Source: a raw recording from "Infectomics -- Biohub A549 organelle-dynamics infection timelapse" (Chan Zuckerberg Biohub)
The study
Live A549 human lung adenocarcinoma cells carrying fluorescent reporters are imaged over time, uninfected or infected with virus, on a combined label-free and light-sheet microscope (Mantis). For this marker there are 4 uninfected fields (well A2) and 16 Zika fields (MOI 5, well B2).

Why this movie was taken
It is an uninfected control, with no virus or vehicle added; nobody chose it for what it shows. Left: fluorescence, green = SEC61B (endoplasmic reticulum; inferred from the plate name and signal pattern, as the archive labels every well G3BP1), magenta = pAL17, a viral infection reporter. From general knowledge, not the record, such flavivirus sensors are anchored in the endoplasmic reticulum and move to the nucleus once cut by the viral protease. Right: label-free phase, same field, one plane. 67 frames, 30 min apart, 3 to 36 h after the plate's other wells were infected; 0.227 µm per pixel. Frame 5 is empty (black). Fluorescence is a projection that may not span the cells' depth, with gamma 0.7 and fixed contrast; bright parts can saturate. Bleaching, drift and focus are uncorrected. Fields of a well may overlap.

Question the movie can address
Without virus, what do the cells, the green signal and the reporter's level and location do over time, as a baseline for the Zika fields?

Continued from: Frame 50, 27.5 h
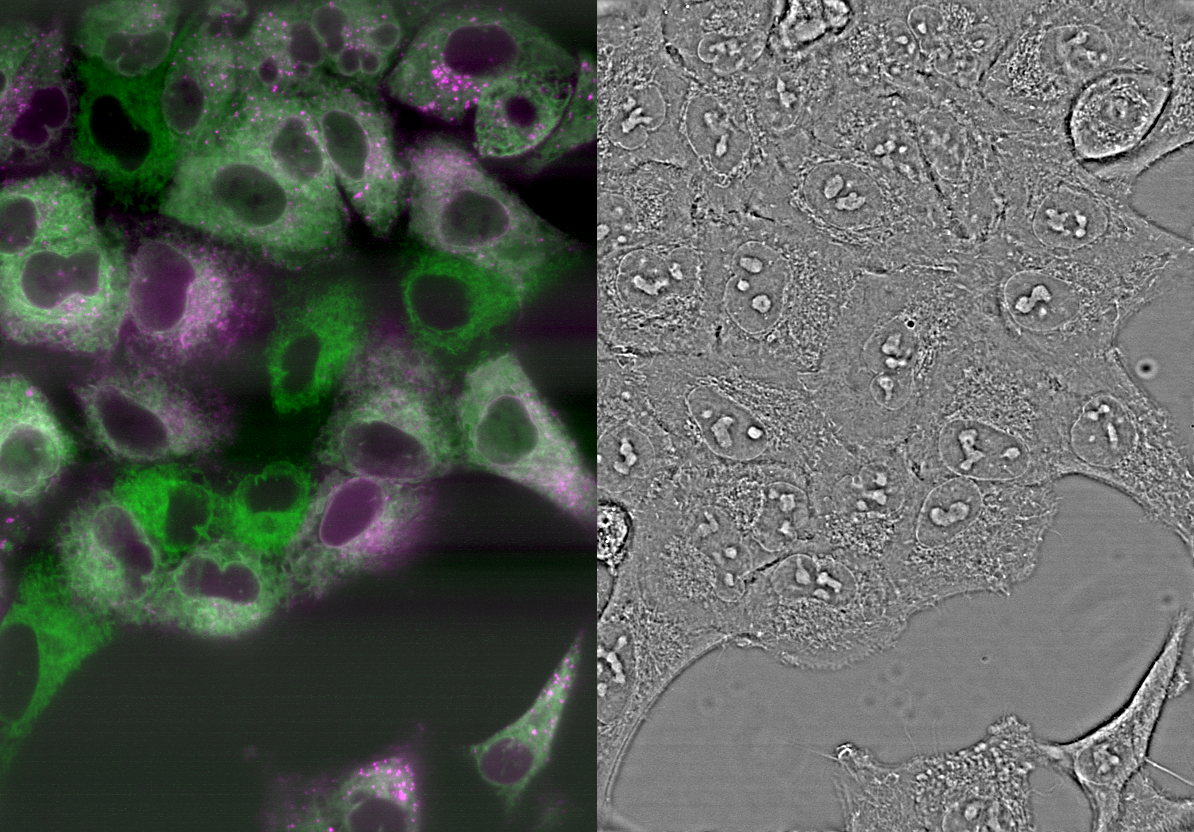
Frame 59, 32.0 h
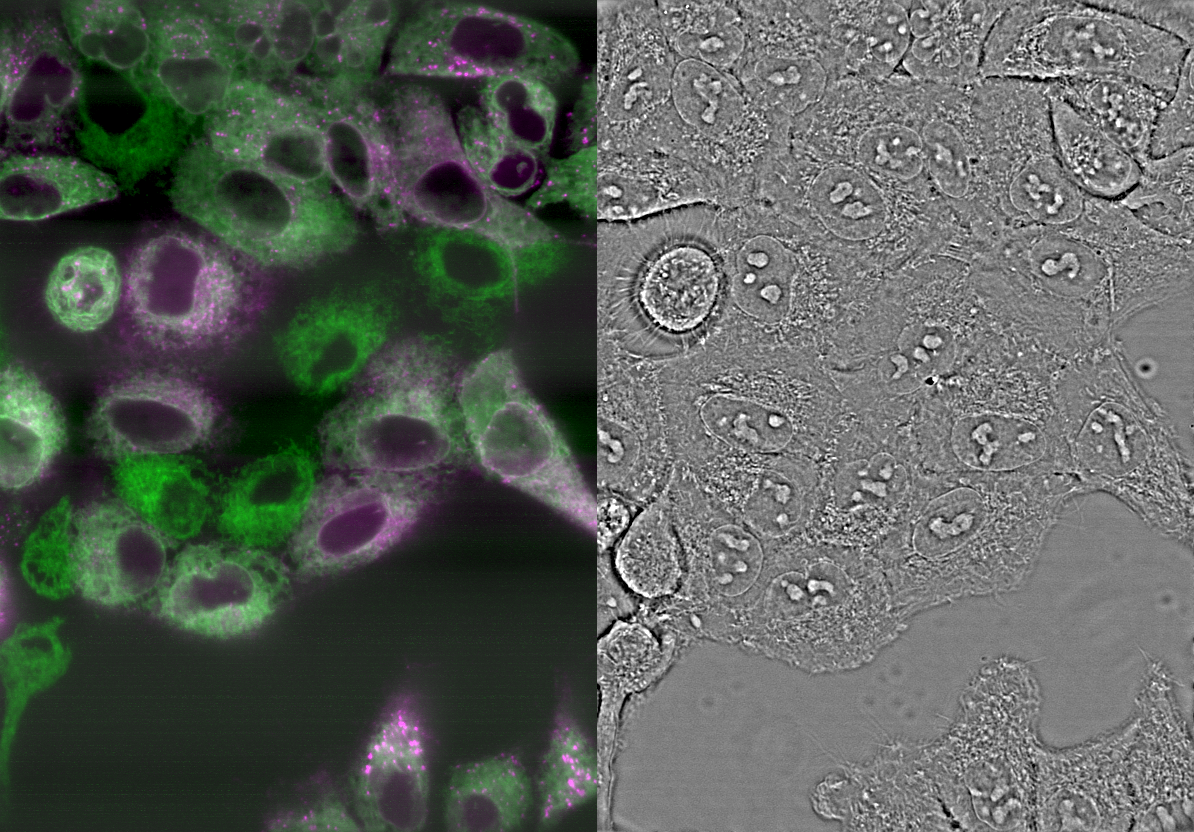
Division is still reshaping this uninfected sheet, and one mitosis again shows nuclear pAL17 dispersing and returning without virus. The compact upper-right cell was intact at 28.0 h but has lost its nuclear outline by 28.5 h. It stays round through 30.0 h, separates into two blebbing bodies at 30.5 h, and by 31.5 h SEC61B encloses pAL17-bearing nuclei, one pinched into lobes, which again fits reimport. Its mitosis took about 2 h, longer than most here.

At the left, the cell with a notched nucleus draws in from 31.0 h as pAL17 puncta cluster in the notch, perhaps near the centrosome. Its nucleoli and nuclear outline are lost by 31.5 h. By 32.0 h it is round on radial retraction fibres, with layered ER around irregular ER-poor patches, probably chromosomes in prometaphase. Below it, the large SEC61B-dominant cell loses its nucleoli at 31.0 h, contracts around an ER-poor band, probably chromosomes, at 31.5 h and forms two linked, SEC61B-rich daughters by 32.0 h, with almost no pAL17.

The separate nuclear bodies at the top still look distinct, each with nucleoli, so micronuclei or stable lobes now seem likelier than delayed merging. Interphase SEC61B-dominant nuclei stay dark.

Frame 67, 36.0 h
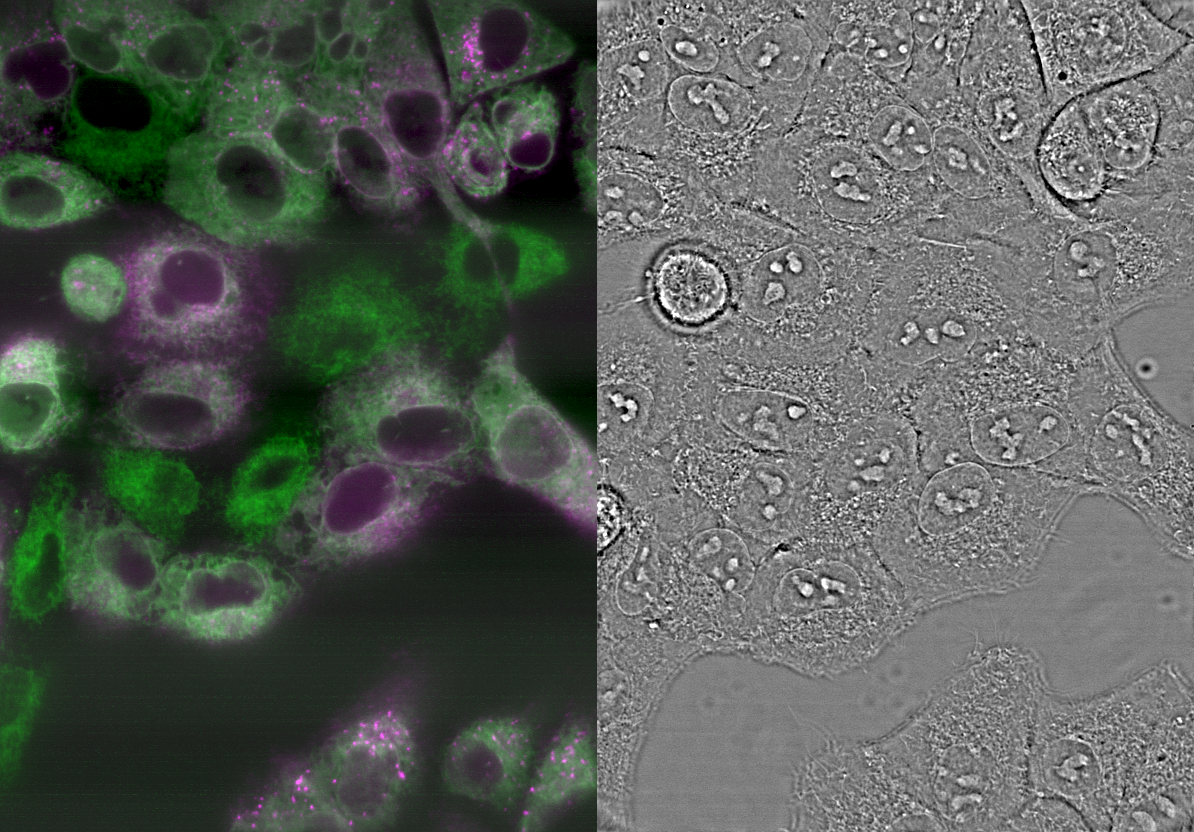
One cell seems to be failing to complete division while the rest of the sheet carries on. The rounded left-hand cell stays round from 32.0 to 36.0 h, whereas earlier cells formed daughters within half an hour to two hours of losing their nuclear outline. It shrinks from about 17 to 15 µm across, mostly by 33.5 h, loses most retraction fibres, and after 35.0 h its layered ER gives way to a diffuse SEC61B signal with no clear ER-poor centre. Mitotic arrest turning towards death is my guess; slippage or a focal change could contribute, and no lysis is visible.

The two SEC61B-rich bodies at the left border flatten from 32.5 h, with SEC61B-rimmed, pAL17-dark nuclei and new nucleoli, and spread along the margin, confirming them as daughters. The upper-right daughters instead remain compact and pressed together, still with nuclear pAL17. A pAL17-filled nucleus beside the round cell is split by a deep cleft at 35.0 h and shows a small lobe by 36.0 h but keeps its nucleoli, again folding without division.

The uninfected baseline is therefore growth, migration and occasional stalled division, with stable, cell-specific pAL17 patterns: nuclear reporter alone does not indicate Zika, and SEC61B-dominant nuclei remain dark.

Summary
These uninfected A549 cells grow as a crawling, proliferating sheet while SEC61B-marked ER continually changes shape with them. Edge cells crumple and re-spread their lamellae (4.5-11.5 h), and incoming cells narrow the open substrate by 36 h. At least ten cells form daughters, from the edge cell (7.0-8.5 h) to the SEC61B-dominant cell at the left (31.0-32.0 h), with probably two more at the left border. As cells enter mitosis, nucleoli fade, the SEC61B-lined envelope is lost, and layered ER surrounds an ER-poor, probably chromosomal centre. Daughters follow in half an hour to two hours, and SEC61B encloses their nuclei again within about an hour.

pAL17 follows this cycle where the mother had a nuclear pool. It disperses when the envelope breaks down (7.5 and 15.0 h) and refills daughter nuclei (8.5 and 16.5 h), which fits reimport of soluble reporter. SEC61B-dominant mothers instead give daughters with dark nuclei (14.5, 19.0 and 32.5 h). One left-hand cell, without a nuclear outline from 31.5 h, had not divided by 36.0 h and may be arrested or dying.

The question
The movie answers location clearly and level partly. Without virus, ER remains a perinuclear network in interphase, apart from division and shape changes. pAL17 ranges from undetectable to ER, puncta and filled nuclei, already at 3.0 h. Even filled nuclei hold less than their own cytoplasm, typically 0.3-0.8 of it, and greyish nuclei show no more than overlying ER would give. No interphase cell clearly shifts reporter from ER to nucleus, whereas 7.5-8.5 and 15.0-16.5 h show mitotic release and return. In one Zika field of this experiment, by contrast, most measured nuclei exceeded their cytoplasm by 23.5 h, commonly twofold or more by 32 h. That fits ER-anchored flavivirus sensors, which release a nuclear reporter when cut [PMC9640912]. A Zika readout should therefore use each cell's nuclear-to-cytoplasmic ratio, follow single cells and exclude recent divisions.

Median pAL17 over the cells falls about a third by 36.0 h and SEC61B about a quarter. Two other fields of the well show similar falls, so the decline is general rather than specific to these cells, but bleaching, dilution by growth, focus and cell turnover cannot be separated. All are fields of one well, so how often each pattern occurs remains uncertain.

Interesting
First, daughters appear to inherit the mother's nuclear pAL17 pattern. This could reflect a lasting difference in expression, leaky cleavage or reporter integrity between cells. I am fairly confident of the pattern, not the cause. Sorted clones, immunoblots for reporter fragments and an uncleavable sensor would test it.

Second, nuclei fold deeply and often recover: a cleft in a daughter of the 16.0 h edge division (21.0 h) opens by 24.5 h, with nucleoli retained. Pliable envelopes under cytoskeletal force could explain this. The folding is clear, the mechanism a guess. Lamin and actin imaging with myosin inhibition would test it; 3D imaging with a chromatin marker would separate lobes from the possible micronuclei at the top, which stay distinct from 27.0 to 36.0 h.

Third, the left-hand cell stays round for at least four hours, shrinks and loses its layered ER. Mitotic arrest turning into death is plausible, with moderate confidence at best; light damage or reporter burden could contribute. In other human cells, misaligned chromosomes wrapped in ER delay mitosis and promote micronuclei [PMC9066052], a possible link to both oddities that this movie cannot test. Chromatin and caspase markers, reduced illumination and reporter-free controls would help.

